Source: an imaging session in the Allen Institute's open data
# Pictures hold VIP cells down in two patches of visual cortex and much less in two others

When an hour of flashing pictures ended and the screen stayed grey, the VIP interneurons in this mouse's primary visual cortex became far more active than they had been during the task, and remained so for five minutes. So did those in the neighbouring area LM. VIP cells in two other visual areas, AL and AM, recorded at the same moment, hardly changed. They followed the animal's movements more closely than the rhythm of the screen.

The hold that pictures had on these cells was also local. Of eight familiar pictures, one suppressed the patch of primary cortex far less than the rest, and three quarters of its VIP cells were most active during that picture. Almost no cell in AL or AM shared this preference. VIP cells are often described as relaying one state signal to the whole cortex. In this animal, each patch combined vision and movement in its own way.

## The cells and the experiment

VIP cells are inhibitory neurons, named for the vasoactive intestinal peptide they make. Other work has established that they inhibit somatostatin interneurons, which in turn inhibit pyramidal cells, so active VIP cells tend to release the local circuit from inhibition. Somatostatin cells inhibit them back. Running excites VIP cells, and high-contrast patterns suppress many of them (Millman and colleagues, eLife, 2020). With familiar pictures, they ramp up between flashes and climb further when a flash is left out (Garrett and colleagues, eLife, 2020).

The mouse, a male of almost seven months, was head-fixed on a running disc. A picture appeared for a quarter of a second every three quarters of a second, and licking when it changed earned water. On 195 occasions a flash was omitted. The mouse had seen these pictures in 55 earlier sessions but omissions in only one. Five minutes of grey screen came before and after the hour-long task, and ten repeats of a 30-second film ended the session.

For 39 minutes the mouse licked freely, catching 57% of changes but also licking at 7 of 19 sham changes. It then largely gave up, catching 6%, while running faster and with a wider pupil.

Two-photon imaging followed the calcium indicator GCaMP6f at two depths per area, between 150 and 295 µm. There were 62 clear cell bodies: 24 in primary visual cortex (V1), 13 in the lateral area (LM), 13 in the anterolateral area (AL) and 12 in the anteromedial area (AM). Activity is given in SD, the standard deviation of each cell's own signal during the task. All measurements come from this one session, and each area is represented by one small patch.

## The omission ramp is strong in V1 and LM and almost absent in AL

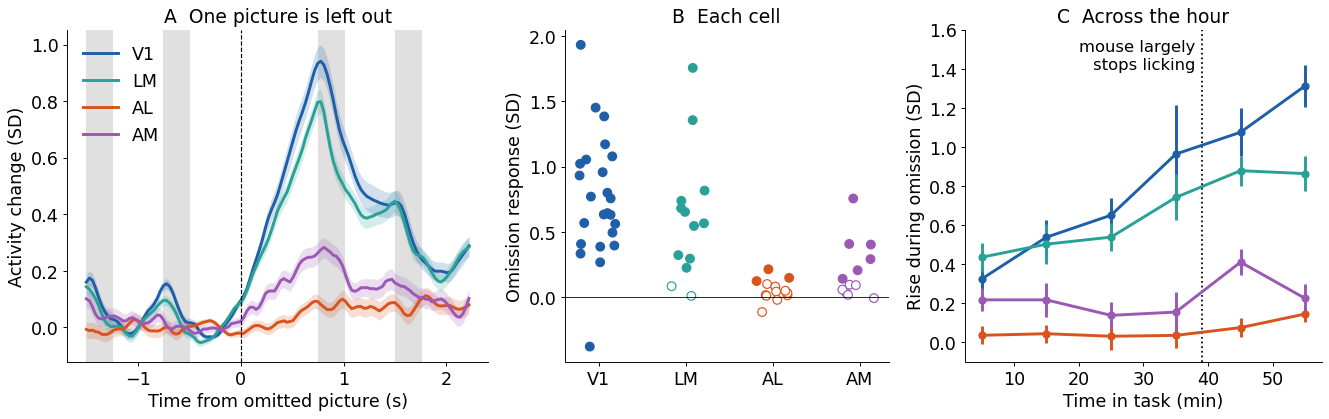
*A: mean activity around an omission; grey bars are pictures, and shading is standard error. B: single cells, filled where the response exceeds chance. C: the rise in successive ten-minute periods.*

V1 and LM behaved as expected. In 33 of their 37 cells, activity crept up during each grey gap and fell when the next picture arrived. When the picture failed to come, the climb continued until 0.77 s after it was due, the moment the following picture cut it off. Omissions excited 23 of 24 V1 cells and 11 of 13 LM cells, with area averages of 0.76 and 0.62 SD, or 28% and 25% of baseline fluorescence.

AM cells averaged 0.21 SD, with 6 of 12 responding. AL cells averaged 0.06 SD, with 3 of 13 responding, and the strongest of them reached less than a third of the V1 average. Depth does not explain this: at 245 µm, V1 cells gave 0.95 SD and AL cells 0.05. Nor were the AL cells too dim, since they were typically brighter than those in LM. Running and pupil barely changed during the ramp.

An analysis of many sessions of this task found no significant difference between VIP cells in V1 and LM (iScience, 2025, 28:111728), which agrees with this mouse. That study did not cover AL or AM. The likeliest reading is that a patch rebounds only as far as pictures have pushed it down, and that most pictures pushed these AL and AM cells down very little. This could be a property of the areas. It could also be that these patches viewed a part of visual space that the screen stimulated poorly, since their receptive fields were not mapped.

## Without pictures, the release lasts minutes

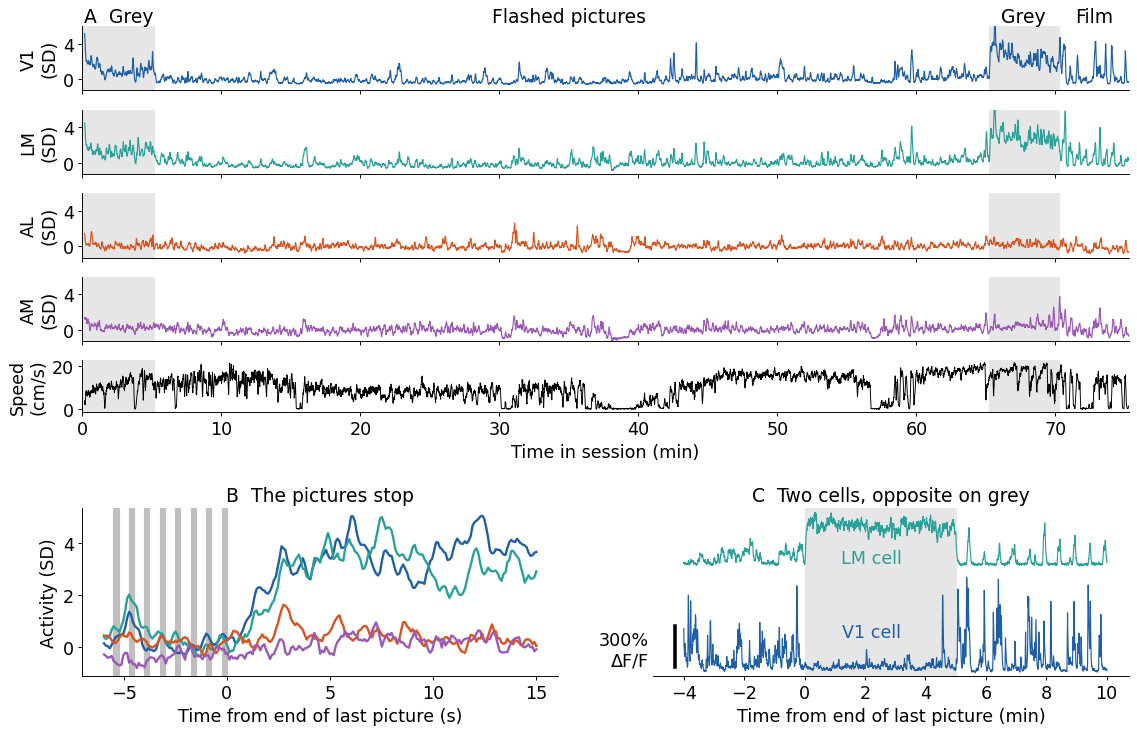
*A: the whole session. B: the end of the task, a single event. C: an LM cell that stays active on grey and a V1 cell that falls quiet.*

The end of the task was in effect an omission that never ended. V1 and LM cells climbed for about three seconds and settled 3.5 SD above their task average, roughly three times the size of the late omission responses. In the fifth minute of grey they were still 2.0 SD up.

Over the whole grey period, V1 cells were 2.1 SD and LM cells 2.6 SD above the last five minutes of the task. AM cells rose by 0.3 SD and AL cells by 0.15. The rise exceeded ordinary slow fluctuations in 28 of 37 V1 and LM cells, against 4 of 25 in AL and AM. The mouse ran no faster, at 16 cm/s against 17, and its pupil was only about 5% wider. The grey period before the task showed the same split at half the size, 1.1 to 1.2 SD in V1 and LM against 0.2 in the other two, so a one-way drift cannot produce it.

For most V1 and LM cells, then, the task was an hour of suppression. A signal that is present before the first flash and persists for minutes after the last needs no violated expectation. A steady excitatory drive would suffice, repeatedly interrupted by inhibition that each picture recruits, probably through somatostatin cells. Spike recordings in this task likewise suggest that ramps in visual cortex are after-effects of the preceding picture (Nitzan and Buzsáki, Science Advances, 2025).

This account does not fit every cell. One bright V1 cell at 245 µm had a large omission response, 66% of baseline fluorescence, yet its large bursts fell from about nine a minute to one on the final grey screen, and resumed when the film began. On the first grey screen it burst at about half its early task rate. Changing visual input seems to help drive it, perhaps through the end of each picture.

Across V1 and LM, a cell's omission response was a poor guide to its activity on grey. The rank correlation was −0.04 for the final grey screen and 0.33 for the first, or 0.26 and 0.45 with responses expressed as a fraction of baseline fluorescence. Fast rebound and sustained release may therefore be partly separate properties.

## The ramp grew through the hour, even after the mouse lost interest

If the ramp expressed eager anticipation of the next picture, it should have faded when the mouse stopped working. In V1 it grew fourfold, from 0.32 SD in the first ten minutes to 1.31 in the last ten. In LM it doubled, from 0.43 to 0.86. V1's growth was gradual and began well before the mouse gave up. The cells largely kept their ranking, with a correlation of 0.82 between the early and late responses of V1 and LM cells.

Faster running explains only part of the growth. Among omissions at 10 to 17 cm/s, V1 still gave 0.73 SD before the mouse gave up and 1.13 afterwards. Resting brightness rose by just 10% in V1 and under 20% in LM.

Licking explains another part. In the first 20 minutes, V1 rose by 0.23 SD at the 47 omissions with a lick nearby and by 0.56 at the 25 without. Yet lick-free responses themselves nearly doubled, to about 1.0 SD at 70 omissions after the mouse gave up. The spike recordings cited above also found omission responses growing through the session.

Elapsed time, satiety and arousal changed together here. One guess is that the drive beneath the suppression strengthened over the hour, which would also explain why the second grey period released twice as much activity as the first.

## Neighbouring cells share a favourite picture

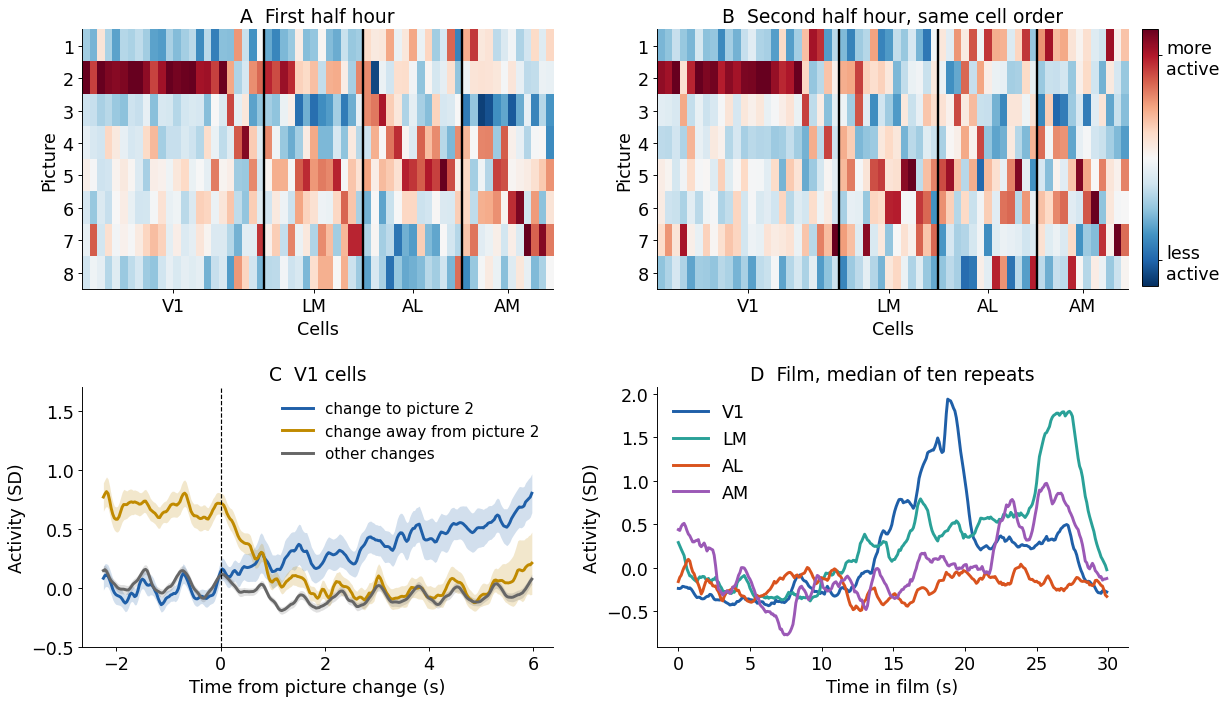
*A, B: each column is one cell's relative activity under the eight pictures, after allowing for running, pupil, licking and drift. C: V1 around picture changes. D: the four areas during the film, as the median of ten repeats.*

Although flashes mostly suppressed these cells, it mattered which picture was flashing. The level of activity during a run of repeats depended on the picture in 54 of 62 cells, including every V1 cell. The preferences were stable. Profiles from the two halves of the task had a median correlation of 0.82, and 35 of the 54 cells kept the same favourite, where chance would give about 7. Patterns of activity from one half identified the picture in 69% of runs in the other half, against 12.5% by chance.

In V1, 18 of 24 cells had the same favourite, here called picture 2. They were spread across the imaged field and over both depths. Only 3 of 13 LM cells preferred it, and at most one of the 25 in AL and AM, so it did not simply arouse the animal. Running speed did not differ between pictures, and the effect was at least four times larger in cell bodies than in the surrounding tissue. AM had a pattern of its own: 11 of its 12 cells distinguished the pictures, and picture 3 held the patch 0.35 SD below the other seven.

Picture 2 seems to have won in V1 by suppressing least. Other pictures cut the V1 cells' inferred firing by nearly 90% within a fifth of a second. Picture 2 cut it by about 40%, from a higher level. Its advantage over other pictures built slowly, from 0.14 SD on the first flash to 0.66 on the eighth, and was mostly gone a second after a different picture appeared. Recovery thus took several seconds, whereas suppression was quick. It was also incomplete, since picture 2 lifted V1 only a third to a half of the way to its level on grey.

The film also divided the areas. It drove repeatable activity in 16 of 24 V1 cells, 11 of 13 LM cells and 11 of 12 AM cells, but in only 3 of 13 AL cells. LM peaked about 27 s into the clip in nine of ten repeats. V1's peak near 19 s was less dependable. Its largest burst fell between 15 and 20 s in only five repeats, and that burst was missing from the two that the mouse spent mostly standing. The LM cell that had stayed active throughout the grey screen was nearly silent for two thirds of the film, then became active at the same passage every time, with a correlation of 0.86 between repeats.

A plausible mechanism is that neighbouring VIP cells share inhibition that pools contrast over one region of the scene. A picture with little contrast in that region would suppress the whole patch only weakly, while patches looking elsewhere would favour other pictures. This is a guess, because the content of the pictures could not be examined.

## Movement acts differently in each patch

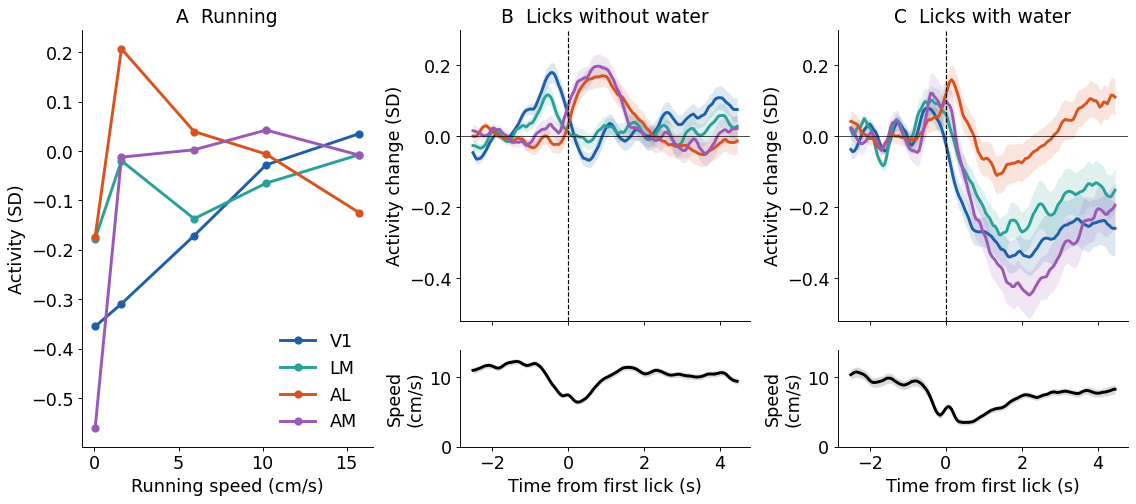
*A: activity against running speed during the first 39 minutes of the task. B, C: activity and speed around the start of licking, without and with reward.*

All four populations rose when the mouse set off from rest, by 0.16 SD in V1, 0.21 in LM, 0.29 in AL and 0.44 in AM. Beyond that they diverged during the task. V1 activity climbed steadily with speed, by 0.4 SD from standing to the fastest running. AM acted like a switch, gaining 0.55 SD between standing and the slowest walk and nothing further. AL was most active during slow movement and declined by about 0.3 SD at high speed, although this decline weakened when periods of licking were left out. LM depended little on speed.

These shapes were not fixed. On the first grey screen, V1 too gained nothing beyond walking pace. Running is thought to reach VIP cells largely through acetylcholine, and one such input could look graded in cells held down by pictures and switch-like in cells that are not.

AL and AM also marked a particular act. On 201 occasions the running mouse licked, usually slowing as it did so, received nothing and ran on. AL cells rose by 0.15 SD and AM cells by 0.18, peaking about 0.8 s after the first lick, while V1 and LM showed no rise at that time. The small V1 and LM bump just before these licks came mostly from preceding omissions and flashes.

The AL and AM response survived allowance for brain motion. Braking did not explain it, since it was absent in 88 slowdowns without licking and was as large when the mouse barely slowed. It was also absent in 76 licking bouts made while standing still, although those came from a few episodes and may have been grooming contacts with the spout. AL and AM may receive additional motor or frontal input related to the attempt to get water. A response to the missing reward is also possible.

## Drinking quietened the cells

Reward has been reported to activate most VIP cells across the cortex in mice learning an auditory task (eLife, 2022, 11:e78815). This well-practised mouse showed the opposite. One to three seconds into 83 rewarded licking bouts, 29 of 62 cells were suppressed and at most 4 were excited. Activity fell by 0.39 SD in AM, 0.31 in V1 and 0.23 in LM, and hardly at all in AL. The clearest exception was one AL cell, which rose by about 1 SD during drinking.

Rewards always followed a picture change, and late in the session unrewarded changes did lower LM activity by about 0.2 SD, with no reliable effect in V1. While the mouse was working, however, caught changes lowered V1 by 0.34 SD and missed ones by only 0.05. In AM the corresponding figures were a fall of 0.44 and a rise of 0.05.

The mouse also slowed to drink and its pupil narrowed by about 5%. Allowing for both left roughly half to two thirds of the suppression. Even so, the fall was deeper the more the mouse slowed, and it was absent in the 11 rewards taken from a standstill, when V1 and AM activity was already low.

One guess is that drinking an expected reward is a brief low-arousal state in which the drive to VIP cells is withdrawn; the water itself cannot be separated here from the prolonged licking. The published activation may belong to outcomes that still teach the animal something, though this session cannot test that.

## Few cells ignore the screen entirely

Only three or four cells, all in AL, showed no detectable relation to flashes, omissions, picture identity, grey screen or film, and at least two of those followed behaviour. AL was not blind, however. Nine of its 13 cells had picture preferences, if weaker ones than in V1. What AL largely lacked was the cycle of suppression and release.

The timing of flashes, omissions and changes predicted about a tenth of the variance of V1's average activity in held-out stretches of the task, 8% in LM, and about 1% or less in AL and AM. Picture identity predicted about 8% in V1 and 6% in AM. Running predicted 13% in AM and 10% in V1, but only a few per cent at most in LM and AL.

Most moment-to-moment activity remained unexplained by these measures. Pairs of V1 cells correlated at 0.27, V1 and LM pairs at 0.19, and V1 and AL pairs at only 0.04. Between areas, sharing did not simply follow distance: LM cells correlated more with cells in distant AM (0.14) than with those in adjoining AL (0.07).

If these cells disinhibit pyramidal neurons as they do in other experiments, the patches in V1 and LM would have had their gain raised most when the screen was empty, and V1 further when the mouse ran. In AM, gain would have depended more on whether the animal was moving at all. Pyramidal and somatostatin cells were not recorded, so that last step remains an inference.

